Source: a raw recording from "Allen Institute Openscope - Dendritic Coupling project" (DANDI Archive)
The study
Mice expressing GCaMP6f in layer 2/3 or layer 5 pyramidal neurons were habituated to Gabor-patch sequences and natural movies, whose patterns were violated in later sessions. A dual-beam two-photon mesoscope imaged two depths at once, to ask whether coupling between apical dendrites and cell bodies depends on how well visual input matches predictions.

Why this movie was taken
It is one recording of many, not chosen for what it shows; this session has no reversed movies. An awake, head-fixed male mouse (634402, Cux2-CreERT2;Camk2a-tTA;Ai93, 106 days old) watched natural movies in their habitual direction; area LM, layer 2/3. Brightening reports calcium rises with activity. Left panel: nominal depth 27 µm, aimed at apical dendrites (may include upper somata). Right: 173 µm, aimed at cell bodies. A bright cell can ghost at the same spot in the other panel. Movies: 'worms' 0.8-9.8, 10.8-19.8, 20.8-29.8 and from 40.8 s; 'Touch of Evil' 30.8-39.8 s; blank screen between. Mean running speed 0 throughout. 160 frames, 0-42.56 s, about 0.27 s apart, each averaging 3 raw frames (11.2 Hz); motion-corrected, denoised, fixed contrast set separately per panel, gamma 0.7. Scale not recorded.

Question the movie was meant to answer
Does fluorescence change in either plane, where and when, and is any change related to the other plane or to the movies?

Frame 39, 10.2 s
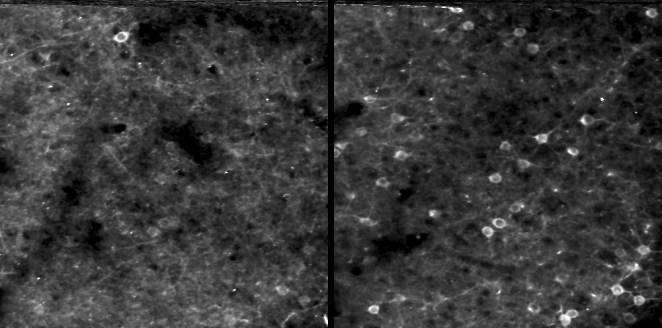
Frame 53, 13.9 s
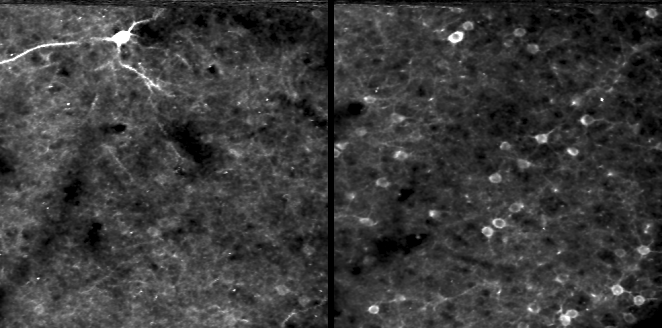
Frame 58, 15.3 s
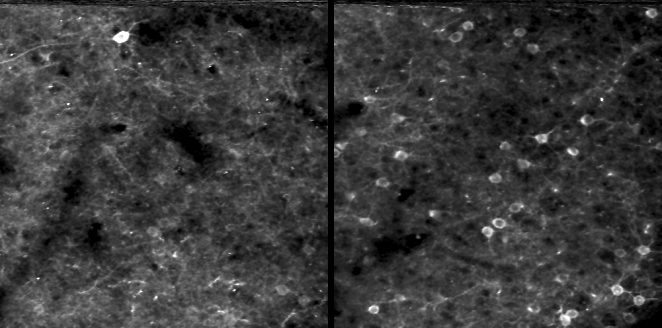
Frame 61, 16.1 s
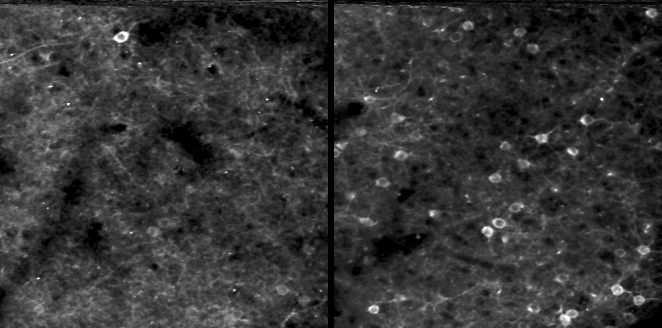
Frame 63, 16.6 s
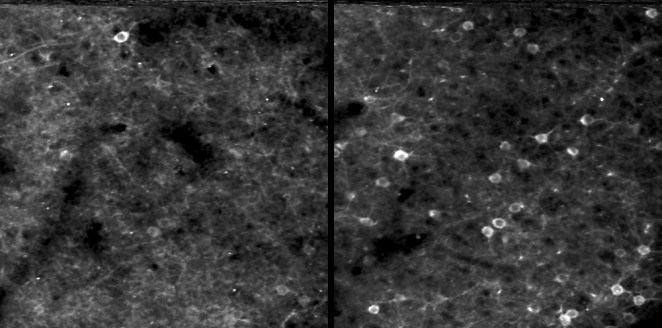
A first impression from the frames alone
A deep structure flashes at onset according to the previous trial, not the current one. The compact deep structure flashes 0.2-0.3 s after three of five onsets (11.0, 31.1 and 41.0 s). Each follows a trial that ended with the lower-right shallow process lit, yet the trial then starting is of either pattern. Measured from the previous onset the delay is almost constant, 10.2-10.3 s. This could be an onset response gated by recent history, or the tail of the earlier sequence running through the blank. Either would mean activity carries information across the 1 s gap. It also flashed at 16.9 s, so the timing is not exclusive, and only three cases exist.

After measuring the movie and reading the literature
A neuron flashes after some movie starts only
In a mouse watching short movies, one visual-cortex neuron flashed just after three of five movie starts, the same three that followed a blank in which another process lit up; with five starts this cannot be told from chance pairing of an unreliable visual response.

Layer 2/3 pyramidal neurons in the mouse visual cortex respond sparsely to natural movies and often skip repeats. Is one cell's skipping set by the trial before? The test that would decide, conditioning on blank activity across the session with gaze and pupil, could not be run on these clips.

What is seen: one deep structure flashes about 0.2 s after 3 of 5 movie onsets (10.97, 31.05, 40.95 s) and not after the other 2; its largest event, at 16.9 s, is off-onset. One shallow process at the lower-right edge lights in the blanks before the same 3 onsets and in neither other case. It starts just after the movies end, so it is active in the blank rather than at the end of a trial.

Could processing have produced it? Motion, brightness steps and crosstalk from the shallow process do not. Averaging three raw frames (0.27 s) and the authors' denoising can blur timing by about a frame and distort small events, and clipping hides peak sizes, but they would not place flashes after only three onsets. Two of the three flashes lack the shallow ghost seen with the third, so a second small neurite remains possible.

What is not shown is any influence of history. Worms after worms gave a flash once and none once, so the preceding movie is not the rule. The constant 10.2 s delay is arithmetic, because onsets are 10 s apart, and it fails at 21.0 s. The onset-locking is rare for this cell alone (p = 0.0004), but 0.15 for any of 283 structures; some structure shows the shallow process's blank pattern with probability 0.30. The opposite pattern also occurs in the same field.

Other days help partly. The matched soma (registration r = 0.84 and 0.66) fires on day 141 at one phase of the Gabor cycle, on 8 of about 33 cycles (R = 0.90, 0 of 4,000 shuffles; best period 1.50 s). Being timed by the stimulus yet often silent is thus within its repertoire. Against a simple onset account, it answered 0 of 5 onsets on day 133. The shallow process is outside the field on both days, so the pairing was never retested.

I favour an unreliable transition response paired with a blank-active process by chance or through an unmeasured state (about 72%). Gating stays possible at a low probability. The nearest opened paper, PMC8397750, reports sparse, gain-variable movie episodes; PMC13496207 describes interval-active and stimulus-active populations. Only this single pairing, over five onsets, is left as new. The record does not report it, and no source paper was found.

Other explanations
1. Onset response gated by blank-period activity, about 10%. For: 3 of 3 versus 0 of 2. Against: 5 onsets; chance 1/10 for a pair fixed in advance and 0.30 for some structure giving the pattern; deep amplitude (0.14, 0.18, 0.23) does not follow shallow amplitude (0.32, 0.36, 0.32). Untested across a session. 
2. Tail of the earlier trial's sequence running through the blank, about 5%. The constant 10.2 s delay carries no information, since onsets are 10 s apart, and it fails at 21.0 s. Needs varied blanks; not run. 
3. Gaze, blink, pupil or arousal: one branch of the favoured account, untested because the clip has no eye data. Running is 0 throughout. No population-wide gating is visible: 2 structures with at least 2 onset hits versus 2.5 expected. 
4. Suppression of the 20.8 s response by the large 16.9 s event, about 8%. For: trace about -1.5 MAD there. Against: does not explain silence at 0.8 s. 
5. Optical, averaging or denoising artefact, about 5%. For: two of three onset flashes lack the ghost, so a second small neurite or non-linear denoising is possible. Against: same position within about 1 px, event images correlate 0.62-0.98, no motion.

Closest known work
Nearest opened: PMC8397750 (passages). Mouse V1 L2/3 cells watching repeated natural movies, including Touch of Evil, show sparse, brief, precisely timed episodes with gain varying over trials and weeks. Same: sparse, timed, unreliable responses that change across weeks. Differs: V1, and no conditioning on the preceding blank in the passages read. 
PMC13496207 (passages): in visual area PM and parietal cortex, stimulus-inhibited cells ramp up in gray intervals and fall at onset, while stimulus-activated cells do the opposite, explained by evoked dynamics rather than prediction. Same: one interval-active element falling at onset and one onset-activated. Differs: 0.2 s audiovisual stimuli, clusters over trials, not one pair. 
PMC10860604 (passages): related dataset, violation responses. PMC10192216 (keyword search, no match). 
Abstract only: PMC2785877, fading memory in cat V1 ensembles; PMC9525174, history dependence of auditory offset responses. 
Left as new: only the trial-by-trial pairing of this one process and this one soma, n = 5 onsets, which chance can explain.

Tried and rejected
Crosstalk of the shallow process as source of the deep flash. Motion or global brightness step. Preceding movie identity as the rule. Population-wide onset gating: 2 observed versus 2.5 expected. A stricter band-passed detector found only two of the four deep events; it missed the visible cases, so the direct trace was used. Three detected peaks with the blank pattern of the shallow process are two points on that process plus its faint deep ghost, so they count as one; the P of 0.007 for three peaks therefore does not apply. A combined check script returned no output and was rerun in parts.

